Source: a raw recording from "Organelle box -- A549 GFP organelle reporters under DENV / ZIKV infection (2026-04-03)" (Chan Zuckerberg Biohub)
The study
Live human A549 lung adenocarcinoma cells, each well carrying one GFP-tagged organelle marker, were filmed in 3D by spinning-disk confocal, either uninfected (two wells) or infected with Dengue or Zika virus.

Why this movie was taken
It is one field of an uninfected control well (A6), one of 17 control fields with this marker, kept for comparison with 9 Dengue and 9 Zika fields. Nobody chose it for what it shows. Left panel: GFP-tagged MAP1LC3B, a marker for autophagosomes, as a maximum projection that may not span the cells' whole depth, with fixed contrast and gamma 0.7; the brightest parts can saturate. Right panel: label-free phase of the same field, one plane, reconstructed from brightfield. There is no infection channel, and the predicted nucleus and membrane channels are not shown. Scale 0.352 µm per pixel. Only 4 frames, at 0, 6, 12 and 18 h after the first; cells can move, divide or detach unseen between them. Filming began a few hours after virus was added to the infected wells. Bleaching, drift and focus are uncorrected. Fields of one well may overlap and are not independent replicates.

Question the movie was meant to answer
In uninfected cells, how do the MAP1LC3B signal, its distribution, and the cells' shape and number compare across 18 h?

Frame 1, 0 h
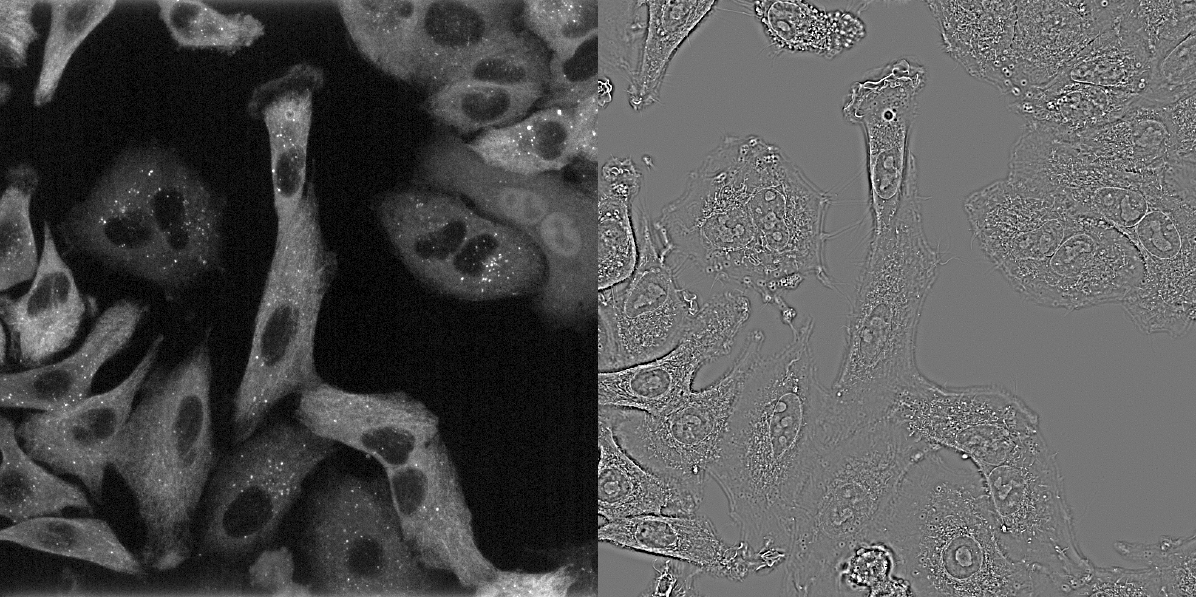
These A549 lung carcinoma cells carry GFP-tagged LC3B, which exists in two pools. Soluble LC3B-I fills the cytoplasm, while LC3B-II, conjugated to phosphatidylethanolamine, sits on autophagosome membranes and concentrates into puncta. Autophagosomes normally fuse with lysosomes, so puncta number reflects the balance of formation and clearance, and a snapshot cannot separate the two. Dengue and Zika are known to alter this pathway; this uninfected well shows how much it varies without virus.

At the start, the cells look like a spread, subconfluent culture, with about a third of the field open and a low-to-moderate autophagosome load. Most LC3B is diffuse and largely excluded from nuclei, with faint fibrous texture that may reflect microtubule association. Puncta vary from cell to cell: a broad, dim cell with at least two nuclei and a binucleate-looking neighbour across the gap hold many, clustered around their nuclei, whereas several brighter cells hold few. Brightness therefore probably tracks reporter expression more than autophagy. One dim cell at the edge of the right-hand group shows more LC3B in its nuclei than its cytoplasm.

An elongated cell extends a ruffled lamella into open space, and just behind it LC3B rings a roughly 3 µm vacuole also seen in phase, possibly a macropinosome or large autophagic compartment. One rounded, blebbed body may be a dying cell.

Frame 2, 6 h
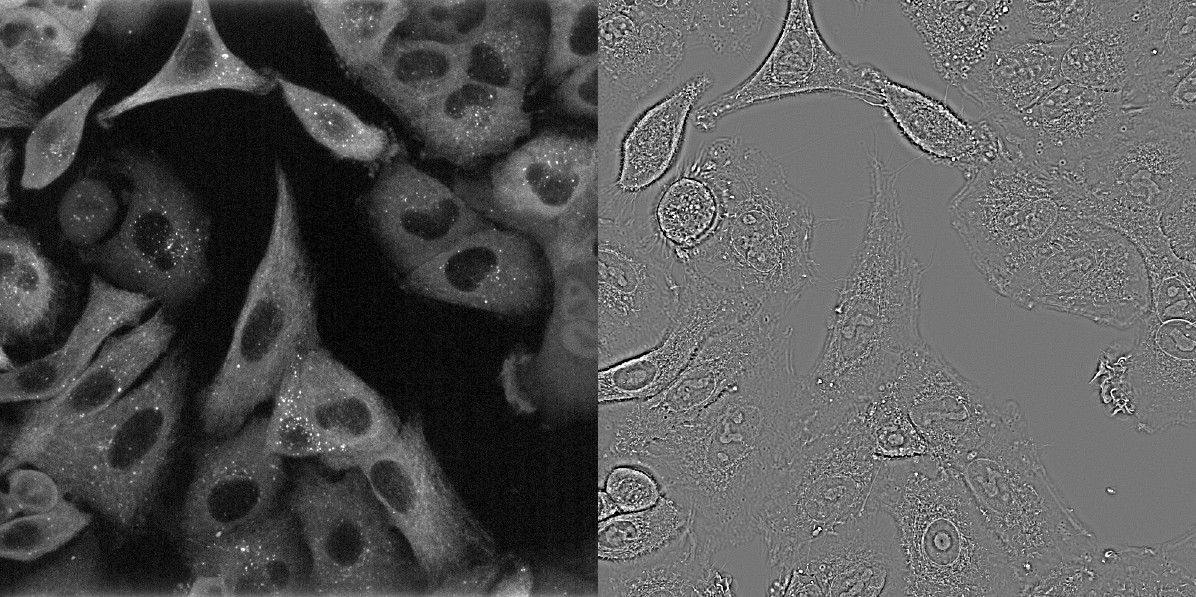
These uninfected cells remain motile and appear to be cycling, with no field-wide shift in LC3B: puncta stay at about 10 per 1000 µm² of cell. Beside the broad dim cell, a similarly dim cell has rounded up. Its LC3B fills the interior without a dark nucleus, a few puncta persist, and a faint dark bar crosses its middle. This suggests mitosis, with the nuclear envelope gone and chromosomes excluding LC3B, although the division itself is not seen. Sparse puncta fit too, since autophagosome synthesis is repressed in mitosis (PMC7138195). The flat cell beside it keeps only the lobed nucleus or nuclei, so my "broad cell with at least two nuclei" was probably two touching cells. The binucleate-looking neighbour across the gap likewise now shows a border between two nuclei, so it is a touching pair, perhaps sisters.

The front elongated cell has left its place, exposing its follower's tapered tip; it may be one of the cells now lining the upper gap. The dim cell with LC3B-rich nuclei apparently pushes a ruffled lamella into open space.

Puncta remain uneven: a compact cell in the lower cluster and one in the upper right-hand group hold many, while neighbours hold few. That fits varied basal autophagy or clearance. The blebbed body is gone, perhaps detached.

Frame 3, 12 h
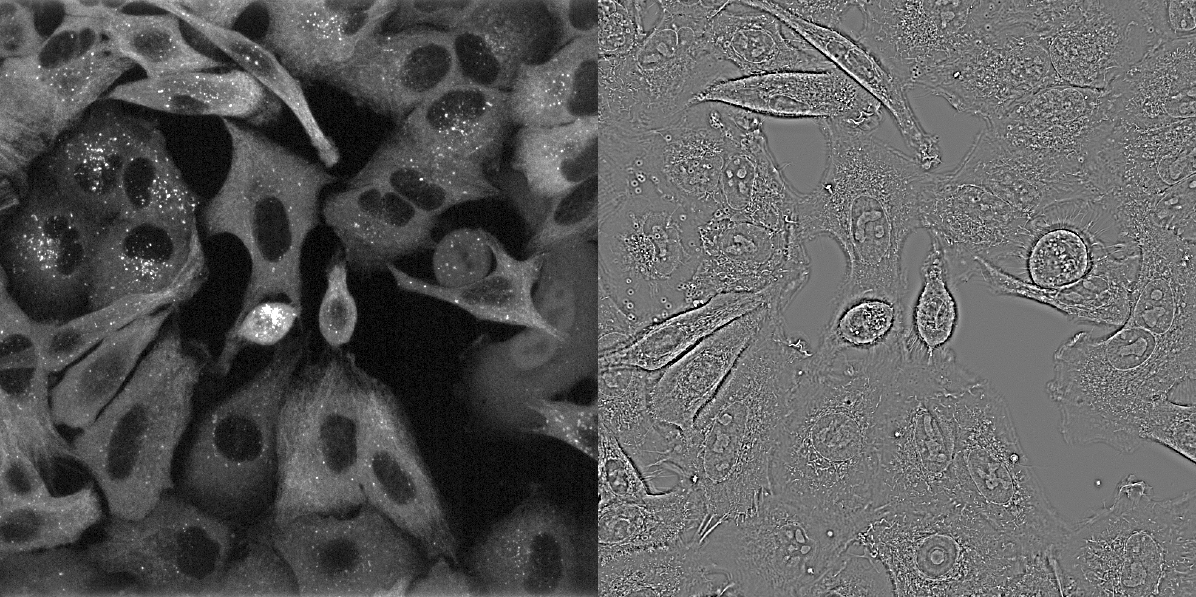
The uninfected cells keep migrating into the gap, and autophagosome load rises chiefly in one patch rather than evenly across the field. Where the rounded and flat dim cells sat, about four spread, dim cells now hold dense, bright LC3B puncta beside their nuclei; puncta in this patch rise roughly fourfold, while the whole field goes only from about 10 to 11 per 1000 µm² of cell. Two may be daughters of the rounded cell, which would support my mitosis reading, but lineage is not resolved. More formation or slower lysosomal clearance would both fit; neighbours with sparse puncta argue against a culture-wide cause such as nutrient depletion. An upper right-hand cell strengthens its own, smaller perinuclear cluster.

The tapered follower has probably advanced about 37 µm and spread across the gap, with mostly diffuse LC3B. Beneath it, a small, rounded cell packed with puncta may be the compact cell from the lower cluster; its thickness may inflate the diffuse signal, and stress is only a guess. A second small, teardrop-shaped cell nearby has few puncta.

A cell has rounded exactly where one of the right-hand touching pair sat. It keeps a few puncta and a dark irregular centre instead of a clear nucleus, so mitosis is likely. The dim cell with LC3B-rich nuclei still shows that pattern as its lamella advances.

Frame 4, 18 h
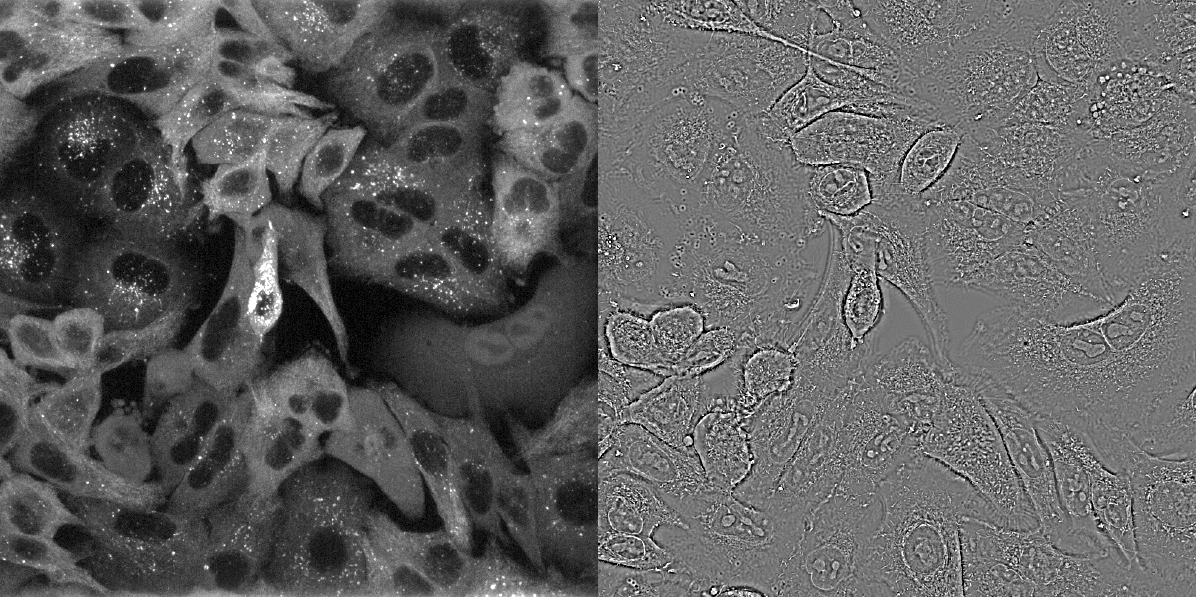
The uninfected cells have nearly closed the gap, leaving about 3% of the field open, and autophagosome load now rises in the right-hand group too. Dense LC3B puncta lie beside its lower nuclei, where they were sparse at 12 h; an upper neighbour that already had a cluster may own some of them. The left-hand dim cells keep theirs, and the field average reaches about 15 puncta per 1000 µm² of cell. Many neighbours remain diffuse. The second patch slightly weakens my argument against a shared cause, but another field in the same well shows no rise, so medium ageing alone is unlikely. Local crowding could contribute, through more formation or slower clearance.

The rounded cell beside this group is gone; two similarly dim, spread cells with puncta now lie there, probably its daughters, which supports mitosis.

The small puncta-packed cell has probably elongated over its neighbour rather than detached, although its outline also resembles the teardrop cell seen at 12 h. Puncta crowd around its now-visible dark nucleus, suggesting continued autophagosome accumulation without obvious death.

The dim binucleate cell spreads broadly into the gap, its LC3B still nuclear and almost puncta-free, so migration here does not require visible autophagosome build-up. Two rounded cells in the lower left, one blebbed, and a flatter one nearby have lost their clear dark nuclei and almost all puncta; mitosis or early stress would both fit.

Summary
LC3B marks autophagy through its lipidated form, which concentrates on autophagosomes as puncta, while the soluble form stays diffuse. Puncta number reflects formation against lysosomal clearance, so it is not a rate. At 0 h these uninfected A549 cells were subconfluent and motile, with mostly diffuse LC3B, dark nuclei and uneven puncta. At 6 h cells were moving into the gap and a dim cell had rounded, probably for mitosis. At 12 h about four spread, dim cells at that site carried dense perinuclear puncta, a small rounded cell was packed with them, and one of a touching right-hand pair had rounded. By 18 h that rounded cell had given way to two probable daughters, puncta had also clustered in the right-hand group, three lower cells had lost puncta and clear nuclei, and the gap was nearly closed. Autophagosome load thus rose patch by patch while growth and migration continued. Perinuclear clustering fits the known dynein-driven transport of autophagosomes toward lysosomes (PMC4906411), which this movie does not test.

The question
Largely answered for this field. Diffuse LC3B stays within a similar range (the median inside cells rises by about 15%), apart from a few bright, thick cells, and remains mostly cytoplasmic in all four frames. Puncta run at about 10, 10, 11 and 15 per 1000 µm² of cell at 0, 6, 12 and 18 h; the rise comes largely from the left-hand patch at 12 h and the right-hand group at 18 h. Three other control fields, one in the same well, stay at about 7 to 10, so this rise is not typical. By eye, nuclei roughly double, from about 30 to about 60, through division and immigration in unknown proportions, and open space falls from about a third of the field to 3%. Shapes shift from spread or elongated around open space to crowded, with some compact or rounded cells at 18 h. Focus and bleaching are uncorrected, and one field cannot represent the wells. Infected fields should be compared at matched time and density.

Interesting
1. Neighbouring dim cells share heavy perinuclear puncta at 12 and 18 h. Related cells may inherit an autophagy or clearance state, or share local conditions such as crowding; this field closed more completely than the other three controls. The pattern is clear; the cause is uncertain, and low diffuse signal makes puncta easier to see. Frequent imaging with lineage tracking, a tandem mCherry-GFP-LC3B reporter and bafilomycin would separate these.

2. One dim, apparently binucleate cell keeps LC3B higher in its nuclei than its cytoplasm through 18 h (roughly 1.2 to 1.9 times), with almost no puncta while spreading. In other cells, SIRT1 must deacetylate LC3 for starvation to induce autophagosomes (PMC4962058), so acetylated LC3B held in the nucleus may limit their formation here; cleaved reporter is an alternative. Persistence is fairly certain, mechanism a guess. Staining endogenous LC3B and starving or activating SIRT1 would test it.

3. The puncta-packed small cell apparently elongates between 12 and 18 h without obvious death. It could be recovering from stress or have blocked flux; identity is only probable, since a second small cell lay nearby. Short-interval imaging with lysosome and caspase reporters would help.

